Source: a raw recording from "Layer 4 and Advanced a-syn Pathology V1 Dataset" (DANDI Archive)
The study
Alpha-synuclein preformed fibrils, which seed Lewy-like aggregates, were injected into mouse primary visual cortex (V1). Neuronal calcium was then imaged in vivo to follow activity in layer 4 (Scnn1a-Cre:GCaMP8s mice, 3-6 months after injection) and at an advanced stage of pathology (Thy1-jRGECO1a mice, 11-13 months).

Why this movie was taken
It is one of many runs, spontaneous or with visual stimulation, and was not chosen for what it shows. It is a spontaneous run in live Scnn1a-Cre:GCaMP8s mouse 1001, 5 months after injection; the file does not say whether fibrils or control were given. Two-photon imaging of GCaMP8s, mainly in layer 4 excitatory neurons; it brightens when they fire and does not label aggregates. Left: fluorescence, fixed contrast. Right: same field, dF/F above each pixel's 30th percentile in this clip, black 0% to white +83%; fine speckle is noise, embossed edges are tissue motion. Excerpt: raw frames 248-847 of 3000 at 10 Hz, 4 averaged per frame (0.4 s), 150 frames, 0-59.6 s clip time. Rigidly aligned (up to 3 px), resized and smoothed; bleaching not corrected. Scale not recorded; the view may be rotated or mirrored.

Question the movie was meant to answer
Without a recorded visual stimulus, does fluorescence change during this minute, and if so where, when and how synchronously across the field?

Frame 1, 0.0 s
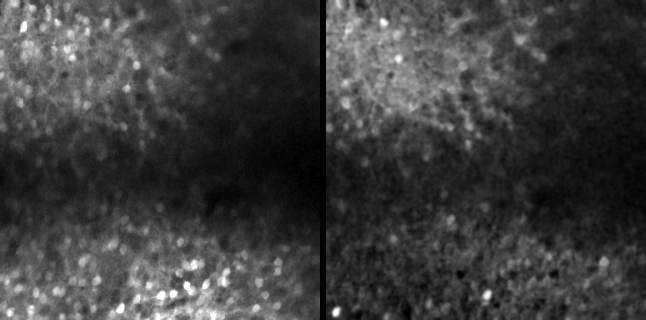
Layer 4 excitatory neurons of visual cortex form the two bright territories here, their GCaMP8s-filled somata sitting in a haze of dendrites, axons and out-of-focus processes, the neuropil. These cells normally receive thalamic input and relay it within the cortical column. When they spike, calcium enters through voltage-gated channels, binds the sensor and brightens it, then is pumped out over the following fraction of a second or more. Without a recorded stimulus, their drive should come from ongoing thalamocortical and recurrent activity, shaped by arousal. The run asks whether that activity is shared or scattered; since the injection is not stated, it cannot by itself show an effect of fibrils. The dim band between the territories is probably shadowed by a surface vessel, so weak signal there need not mean silent neurons.

The clip opens with the network already active across the field. Neuropil and many somata in the upper territory stand about 40% above their own baseline together, and the lower territory nearly 20%. The dim band and the sparsely labelled tissue beside the upper territory are raised by a similar 35-37%, looking dark only because the map damps dim tissue. Shared input is therefore not confined to one local population, although uncorrected bleaching could lift early frames. Dark round gaps in the haze are probably quiet or unlabelled somata. In the lower territory a couple of strongly raised somata point to individual firing. Bright somata in the raw view may simply hold more sensor.

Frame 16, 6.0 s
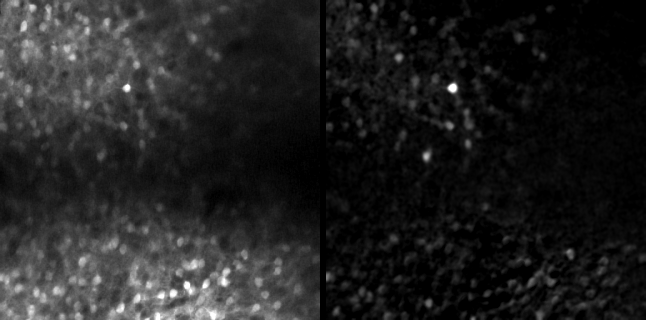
The layer 4 population passes through three shared surges and then falls quiet, leaving a few neurons firing on their own. Upper-territory neuropil peaks by 0.8 s, sags by 2.0 s, swells again around 4.0 s, dips at 4.8 s and surges once more at 5.2 s before dropping to near baseline by 6.0 s. The 5.2 s surge is the lower territory's strongest so far, about 35% above its baseline against 44% in the upper, and the dim band climbs with them. Drive therefore seems to reach the whole field, perhaps through thalamocortical and recurrent input that varies with arousal. These rebounds argue against bleaching as the main cause of the early brightness. Most somata change only about half as much as the haze around them, which points to fine processes rather than uniform illumination as a large part of the signal.

Individual cells only partly follow this rhythm. A soma at the edge of the upper territory, with an attached process that is probably its dendrite, brightens in each surge. A neighbour begins rising at 4.0 s, reaches the top of the display range by 5.2 s and stays there at 6.0 s, when the neuropil has faded, as expected if its burst outlasts shared input. Another soma, near the dim band, peaks at 5.6 s and still stands out. Embossed edges in the lower territory are motion, not firing.

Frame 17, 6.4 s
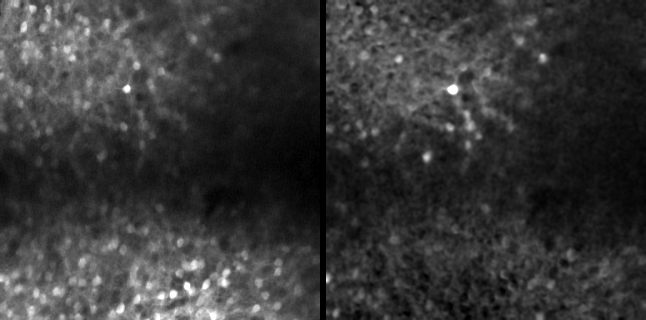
Another shared bout begins abruptly. Within a single 0.4 s step, the upper-territory neuropil climbs by about a fifth of its baseline and the lower territory by about a tenth. That is quick enough for a near-synchronous volley arriving across the network, with GCaMP8s rising fast in the fine dendrites and axons of layer 4 cells; strong neuropil signals are typical of this sensor family (PMC10060165). The quiet at 6.0 s was therefore a brief lull. The dim band and the sparsely labelled margin also climb by a fifth or more of their own baselines, looking faint only because the map damps dim tissue. The bout therefore spans the field, probably seen there through shadowed or out-of-focus processes.

Somata join selectively. The neuron that was already brightest stays at the top of the display range, so any further rise is hidden. A chain of cells or processes beside it brightens, as does a soma at the territory's far edge. Many round profiles stay darker than the surrounding haze, probably cells receiving input without spiking much. The larger gap beside the brightest neuron could instead be a vessel.

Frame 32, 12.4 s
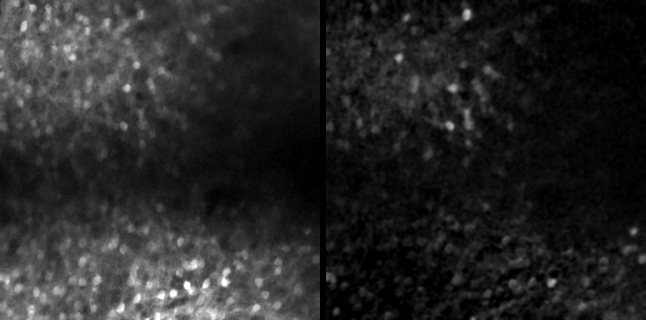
The layer 4 network keeps pulsing, then quiets. The volley at 6.4 s is brief: upper-territory neuropil sags by 7.2 s, surges to its strongest in this interval at 8.0-8.8 s and declines to 10.8 s. It builds again to 12.0 s, then loses about half of its elevation within one 0.4 s step at 12.4 s. The lower territory follows the same course, sinking by 9.6 s in parallel with the upper and reaching its highest level in the interval at 12.0 s. The dim band moves with both, so shared input probably reaches the whole field rather than being sustained in one territory.

Neurons follow this differently. The brightest soma holds the top of the display range until about 9.2 s, dims, rebounds at 11.2 s and drops again by 12.4 s, so it partly tracks the population. The soma with the probable dendrite peaks at 8.0-8.4 s. The one near the dim band instead fades over several seconds, slower than GCaMP8s normally decays after a short burst, suggesting tapering firing or slow calcium clearance. A soma at the upper territory's outer edge peaks at 12.0 s and still stands out at 12.4 s as the neuropil falls, probably from its own firing.

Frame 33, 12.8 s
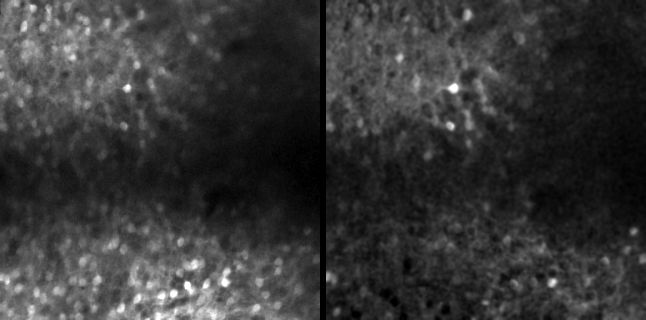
The layer 4 network fires another shared volley, ending the brief lull at 12.4 s. Within one 0.4 s step the upper-territory neuropil rises by about 14% of its baseline and the lower territory by about 9%, while the dim band gains about 16%. This repeats the 6.4 s onset, supporting recurring, near-synchronous input that spans the field.

The neuron beside the larger gap responds most, jumping to the top of the display range as thin processes appear from its soma. These are probably proximal dendrites, where back-propagating spikes would open calcium channels during a burst. The soma with the probable dendrite below it also brightens, but less. The outer-edge soma that was active during the lull holds steady instead, suggesting its firing is not locked to this volley.

Dark round profiles stand out again as the haze brightens around them, so many cells probably receive the input with little spiking, or lack the sensor. The larger gap stays dark too, still compatible with a vessel.

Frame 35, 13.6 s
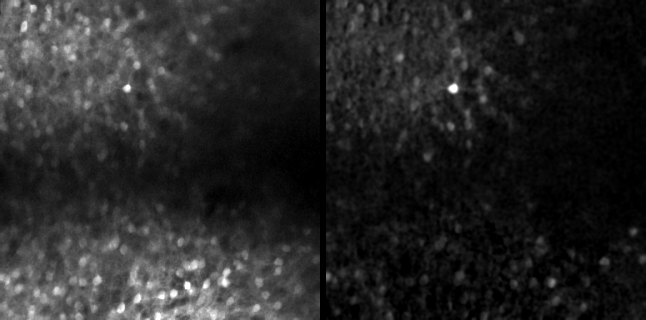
The shared volley ends within about a second, leaving one neuron strongly active. Upper-territory neuropil is still raised at 13.2 s, then drops sharply by 13.6 s, while the lower territory and the faint signal in the dim band fall too. This parallel loss suggests that common input stops rather than that each cell falls silent independently. GCaMP8s decays fast enough to reveal the pause, and fine neurites, with their high surface-to-volume ratio, generally clear calcium quickly. Small tissue movement may exaggerate the drop.

The neuron beside the larger gap remains at the top of the display range as its thin processes fade. It may still be firing, or its soma may be clearing a large calcium load more slowly than its dendrites; saturation hides any early decline. The soma below it and the nearby chain dim with the neuropil, following the volley more closely. A few somata in both territories remain modestly raised, probably from residual calcium or sparse firing of their own.

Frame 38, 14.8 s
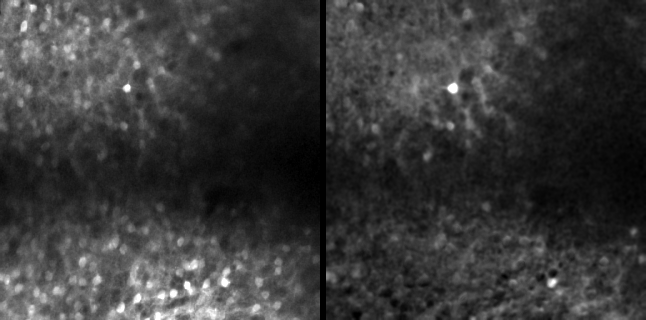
The layer 4 network first finishes falling silent, then fires another shared volley. Upper-territory neuropil reaches its low point at 14.0 s, jumps at 14.4 s by about 13% of its baseline and gains only a little more by 14.8 s, when it is brightest in a patch of haze near the saturated neuron. The lower territory jumps at the same step by nearly as much, and the dim band with it. This onset is as abrupt as the one at 12.8 s, so another near-synchronous, field-wide input fits, with the small further gain perhaps reflecting recurrent excitation or a closely following input.

The saturated neuron stays at the top of the display range through the lull, and its short processes strengthen as the volley returns, so renewed firing is likely. The chain beside the larger gap also brightens, whereas a soma deeper in the upper territory, raised during the lull, fades as the haze rises, consistent with firing outside the shared rhythm. In the lower territory, one bright soma bordered by dark spots probably reflects tissue shift at least partly, so it is weak evidence of a burst.

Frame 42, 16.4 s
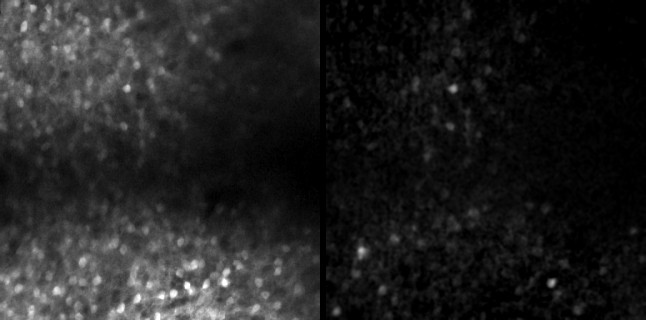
The layer 4 network sustains its volley for about another second, then falls silent together. Upper-territory neuropil dips slightly at 15.2 s, peaks at 15.6 s, drops sharply by 16.0 s and is near baseline at 16.4 s. The lower territory falls over the same steps, again as expected if shared drive is withdrawn. The dip and rebound suggest closely spaced inputs or recurrent re-excitation.

The saturated neuron finally comes off the top of the display range at 16.0 s and dims further by 16.4 s, so its firing has probably slowed or stopped while calcium is cleared. Its drop within 0.8 s makes continued firing through the 13.6-14.0 s lull more likely, though saturation hid its earlier calcium load.

Lower-territory cells behave differently. One soma brightens at 16.0 s as the haze collapses, suggesting firing outside the volley. The soma I called weak evidence at 14.8 s stays bright after the motion relief fades, so it was probably truly active.

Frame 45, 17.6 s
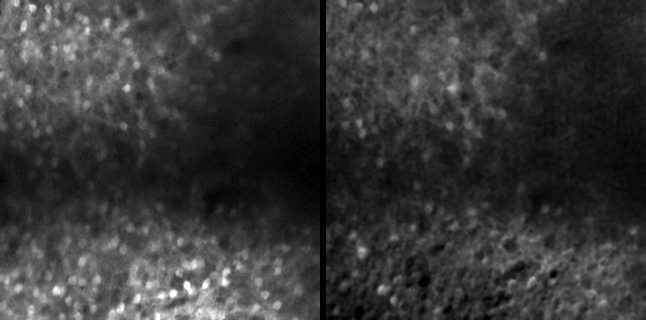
The layer 4 network stays quiet for about another second, then fires a new shared volley. Upper-territory neuropil lifts only slightly at 16.8 and 17.2 s, then jumps at 17.6 s, with the lower territory and the dim band rising at that step. Common input again fits best, but lower-territory motion relief, building from 16.8 s, is strong by 17.6 s. The animal may have moved, and movement or arousal can change cortical drive in awake mice. A small shift in depth could also inflate the lift, especially in the lower territory.

Different neurons lead this time. The formerly saturated neuron keeps fading until 17.2 s and recovers only a little, so it probably adds few spikes. The chain beside it brightens, as do a soma deeper in the upper territory and a small group near the dim band. Participation thus varies between volleys. In the lower territory, the soma that lit up at 16.0 s fades into the motion relief, while a longer-active one remains raised but dimmer.

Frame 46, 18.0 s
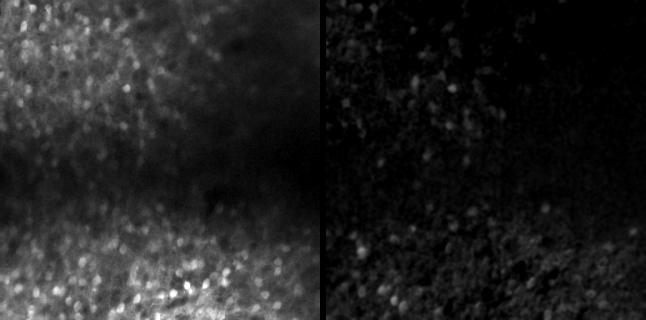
The layer 4 network loses its shared signal within one 0.4 s step, leaving scattered somata modestly raised. Upper-territory neuropil falls by about a fifth of its baseline, to near baseline, while the lower territory loses about an eighth and stays slightly raised. The dim band falls by at least as large a fraction as the upper territory. Withdrawal of common input, followed by fast calcium clearance in thin neurites, fits this best: somata lose only about half as much signal as the haze around them, so uniformly weaker illumination cannot explain it all. The cells in focus stay the same, which argues against a large depth shift, though tissue movement may still add to the change.

The somata that stay above the dark neuropil are better evidence of cellular activity. The brightest upper-territory soma dims but persists, as does one deeper in the territory, and a soma near the dim band holds its signal. Their larger volume probably slows calcium clearance, though some may still be firing. In the lower territory, the longer-active neuron also remains raised, again not following the shared fall.

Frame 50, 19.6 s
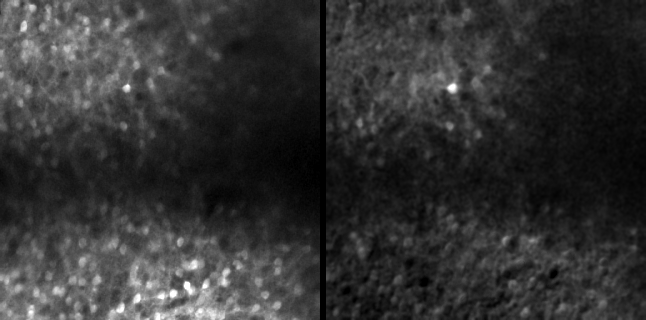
The layer 4 network recovers slowly from the silence, then fires another volley, led again by the neuron beside the larger gap. Upper-territory neuropil creeps up from 18.4 to 19.2 s, perhaps as background synaptic drive returns, then steps up at 19.6 s by about 7% of its baseline. The lower territory gains as much, and the dim band slightly more. This is a modest, field-wide rise compared with earlier onsets. The neuron holds a modest signal until 19.2 s, then reaches the top of the display range within that same step, as expected of a burst. The soma below it stays nearly steady, so tissue shift alone is an unlikely cause.

This neuron barely joined at 17.6 s, when the neuropil rose more, but dominates here. Its recruitment therefore does not simply scale with the shared input, and may depend on which local partners fire. A few somata near the dim band brighten at 19.2 s, just before the volley, and persist, suggesting slightly earlier local firing. In the lower territory, the longer-active neuron fades by 19.2 s, probably as firing stops and calcium clears.

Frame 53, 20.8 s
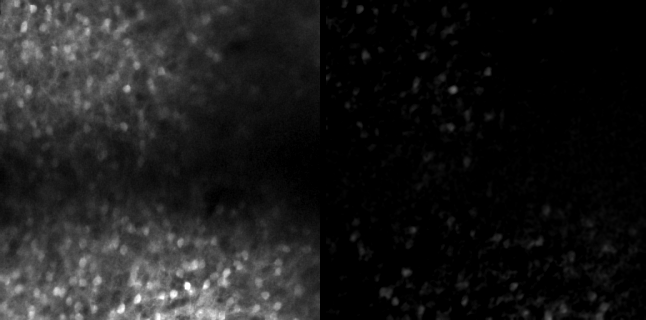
The layer 4 network's volley fades, partly returns, then the shared signal collapses. Upper-territory neuropil falls by 20.0 s, lifts again at 20.4 s and drops to just below baseline at 20.8 s, with the lower territory and the dim band following each step. Brief re-excitation could explain the lift, and withdrawal of input the collapse. In that last step the haze loses about a fifth of its baseline and most somata only about half as much, so uniform dimming of the whole field cannot account for all of it, though some common brightness change may contribute.

The neuron beside the larger gap behaves more locally. It dims at each step from 19.6 s, even as the haze lifts at 20.4 s, suggesting that its burst has ended and calcium is being cleared. The soma below it changes less until the final drop. Several somata deeper in the upper territory stand out at 20.4 s and remain faintly raised at 20.8 s, probably from sparse firing that the first volley did not include.

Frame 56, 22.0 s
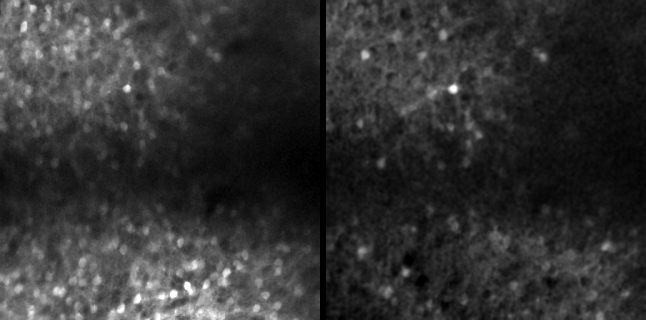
The layer 4 network recovers and fires in two steps, each led by a different neuron. Upper-territory neuropil lifts at 21.2 s, holds at 21.6 s and rises further at 22.0 s. The dim band recovers in step, as in earlier volleys. Most somata gain very little in the first lift while the haze around them gains about a tenth, so renewed activity in fine processes fits better than a uniform return of brightness.

A soma deeper in the upper territory reaches the top of the display range at 21.2 s, then dims over the next two frames even as the haze strengthens, as expected after a short burst. The neuron beside the larger gap rises only modestly until 22.0 s, then flares together with a long process, probably a dendrite carrying back-propagating spikes, although the swelling along it could be another cell. The chain nearby and a pair of somata at the territory's far edge brighten too, but the soma below barely responds.

The lower territory also lifts at 22.0 s, by as much as the upper, while one soma there, bright since 21.2 s, fades; dark spots beside it make motion a partial explanation.

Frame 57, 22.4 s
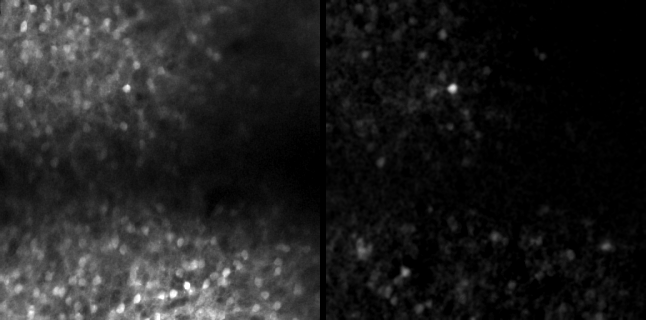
The layer 4 network loses its shared signal within one 0.4 s step, while the neuron beside the larger gap stays strongly active. Neuropil in both territories falls to near baseline, and the dim band falls by a similar fraction. Withdrawn synaptic drive and fast calcium clearance from thin neurites probably explain much of this, since most somata lose only about half as much signal as the surrounding haze; a smaller common brightness change cannot be excluded.

The neuron's soma dims only slightly as its long process almost vanishes. A dendrite clearing calcium faster than its soma would look like this, though continued firing is possible. The swelling along the process stays faintly raised as a separate patch, which slightly favours another cell.

Other somata diverge: the pair at the territory's far edge and the chain fade markedly, while two deeper somata and one near the dim band hold more of their signal, probably from lingering calcium or sparse firing. In the lower territory, the soma beside the dark spots remains raised after they disappear, so it was probably truly active.

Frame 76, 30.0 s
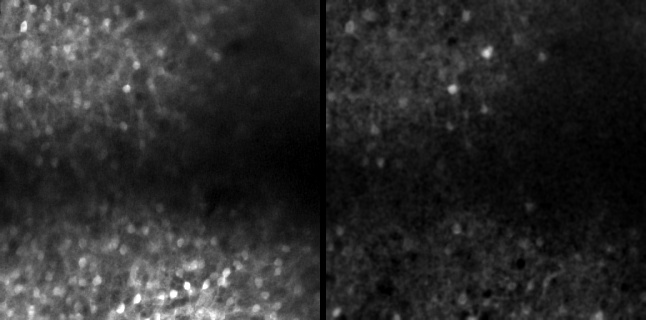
The layer 4 network keeps cycling between shared activity and quiet, while the leading neuron changes. Neuropil is raised at 23.6-24.0 s, then collapses within one 0.4 s step at 24.4 s, losing about a fifth of its baseline in the upper territory and somewhat less in the lower. It recovers over about 1.5 s, drops sharply again at 26.8 and 28.4 s, and is raised once more at 29.6-30.0 s. Abrupt falls about 2 s apart, each followed by a gradual return, suggest recurrent withdrawal of common drive. The dim band follows every cycle, so the swings span the field.

The neuron beside the larger gap dims at 24.8 s, recovers at 26.4 s and then weakens, probably through renewed then reduced firing. Meanwhile, another soma near the upper territory's edge rises from faint at 26.4 s to bright at 27.6-28.0 s and stays so through the 28.4-28.8 s low. Such persistence while its surroundings darken suggests repeated firing of its own. One soma near the dim band also outlasts that low.

At 30.0 s, dark round spots in the lower territory are ambiguous: somata may have shifted out of focus or fallen quieter.

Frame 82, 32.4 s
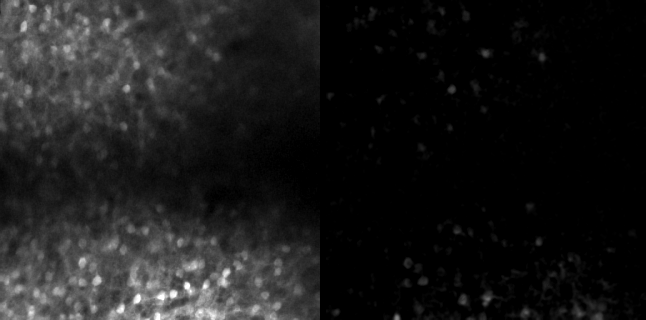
The layer 4 network runs down in stages to its quietest state since 30.0 s, while its active neurons switch off at their own pace. Neuropil in both territories drops by 30.4 s, and the dim band falls in step, as in earlier shared falls. At 31.2 s, however, upper-territory haze rises slightly while the lower territory and the dim band sink below baseline. That divergence favours some remaining local synaptic activity, which is gone by 32.4 s.

The upper territory's two brightest somata fade out of step: the one nearer its outer edge dims from about 30.4 s, whereas the other holds until 31.2 s before declining. These declines last longer than GCaMP8s decay after a short burst, suggesting tapering firing or slow calcium clearance.

In the lower territory, a few somata emerge by 32.0 s and persist as haze falls, possibly from sparse firing, though nearby motion relief weakens that reading. Its earlier dark spots remain unexplained because the surrounding signal now clips to black.

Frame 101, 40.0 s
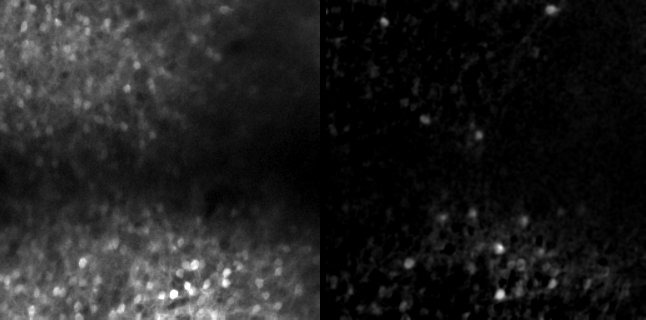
The layer 4 network makes one more strong shared swing, then single neurons dominate until tissue movement changes the view. Neuropil in both territories rises together by about a tenth at 34.0 s, then falls over about a second to 16-18% below baseline at 35.2 s, the dim band with it, before returning to baseline. In the lower territory, one soma brightens strongly by 33.6 s, stays bright through the falling haze at 34.8 s, then fades over the next few seconds. Its neighbour flares later, around 36.4 s, and is still raised at 37.6 s. Separate timing fits independent bursts, with slow decline from tapering firing or calcium clearance. An upper-territory soma is bright from 34.0 s, dips in the deep low and brightens again at 37.6 s.

A second, field-wide lift builds over 37.2-38.0 s. At 38.0 s several lower-territory somata jump together, and from then to 38.8 s the raw view shows different cells in focus, including loss of the earlier bursting soma. A depth shift probably swapped cells into and out of the plane, which supports the out-of-focus reading of the 30.0 s dark spots. Some newcomers may also be firing, but this cannot separate them.

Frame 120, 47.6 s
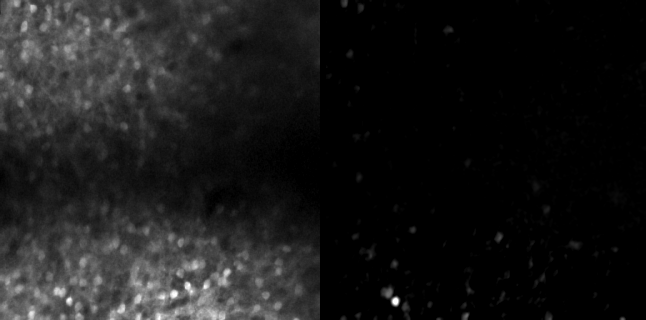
The layer 4 network lifts twice more as a whole, then falls to a deep low through which one neuron stays strongly active. Neuropil is mostly dark at 41.2 s, rises in both territories by about 15% at 42.4 s, fades within a second in the upper territory, lifts again more weakly at 44.4 s and then sinks, reaching its lowest at 47.2 s, 12-19% below baseline. Tissue movement is strong here: fine detail blurs from about 42.4 s and most at 45.6 s, with dark round spots on the map, so these lifts are less secure than the earlier ones. Focus has recovered by 46.4 s, so the 47.2 s low probably reflects less shared activity rather than blur.

Single cells are clearer. A lower-territory soma flares between 42.4 and 44.0 s and stays bright through 47.6 s, in the raw view as well, while its surroundings darken; repeated firing is likely, perhaps with slow calcium clearance. Its dimmer neighbour stays raised too. Another soma, near the dim band, peaks around 45.2 s and fades within about two seconds, as expected if a burst ends. Several lower-territory newcomers from the 38.0-40.0 s shift dim together by 45.2-45.6 s, which could mean reduced firing or their return out of focus.

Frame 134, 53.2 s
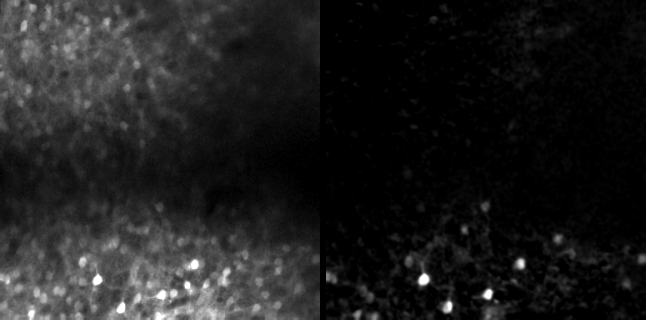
Several layer 4 neurons in the lower territory become strongly active while the upper territory stays near baseline, reversing the earlier imbalance. The pair that outlasted the 47.6 s low fades over the next few seconds, probably as its firing stops. One lower-territory soma emerges by 50.4 s, and by 52.4 s it and three others are bright in the raw view too. One has a short process, probably a proximal dendrite filling with calcium during a burst. Shared local drive could recruit them, since neuropil around them rises only weakly and patchily.

A depth shift around 50-51 s probably helped bring some of these cells into focus, as speckled motion relief appears and the old pair is lost. But surrounding cells look similar at 51.2 and 52.4 s, so the sharp brightening between those times is better evidence of firing. Separately, an upper-territory soma near the dim band is bright by 49.6 s, persists through 51.2 s and is nearly gone by 52.4 s, as expected after its own burst.

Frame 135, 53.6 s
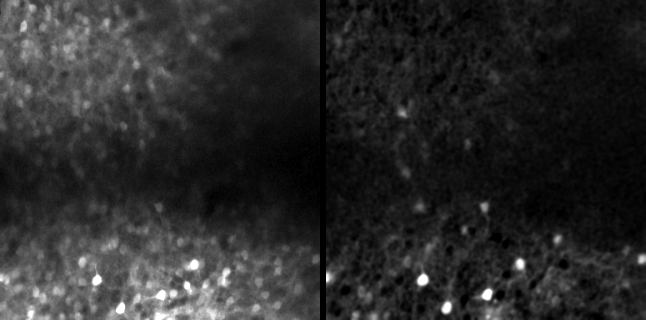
The layer 4 network lifts together within one 0.4 s step, on top of several lower-territory neurons that were already firing. Upper-territory neuropil gains about 13% of its baseline and the lower territory about 9%, but the upper starts below baseline, so the lower ends higher and appears as a raised mesh around dark round spots. The dim band gains about 17%. A near-synchronous input spanning the field fits this, as in earlier volleys, without any need for stronger drive to the lower territory. Slight displacement of the bright somata shows that tissue also moved, so movement may contribute.

Single cells add better evidence. The four strongly active lower-territory neurons stay bright, so they are probably still firing or clearing a large calcium load. One soma near the dim band brightens with its thin process, and an upper-territory soma emerges well above its surroundings, with a fainter one nearer the band, suggesting selective recruitment. The dark spots may be quiet somata or cells shifted out of focus.

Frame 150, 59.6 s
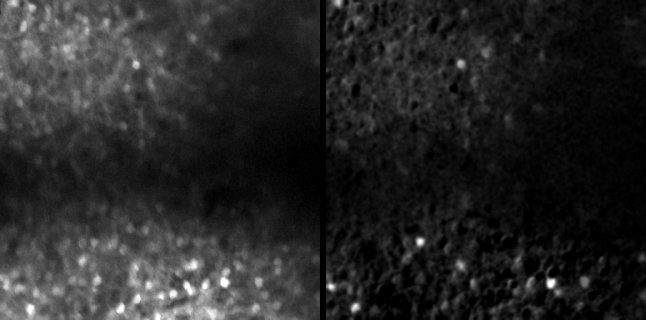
The layer 4 network falls to a shared low and then partly recovers, while activity in the lower territory passes from one set of neurons to another. Neuropil and the dim band are at or below baseline by 54.4-54.8 s, so the 53.6 s volley lasts under a second. The four strongly active neurons outlast it, then fade out of step: three dim markedly by 55.6 s, while the one with the short process declines until about 57.6 s, as expected from tapering firing and calcium clearance.

As it fades, a nearby soma and another deeper in the territory emerge faintly at 56.8 s and brighten by 57.6 s. Both stay bright through the dark surround at 58.4 s, so repeated firing is likely. An upper-territory soma joins at 58.8 s, while its surroundings are still dark, and stays bright in the raw view to 59.6 s. Neuropil lifts briefly around 57.6 s and again from 58.4 to 59.6 s, by about a fifth of baseline in the upper territory, though blur at 59.6 s makes that last level uncertain.

Over this minute, field-wide neuropil swings recur from start to end, and individual neurons fire for seconds within and between them.

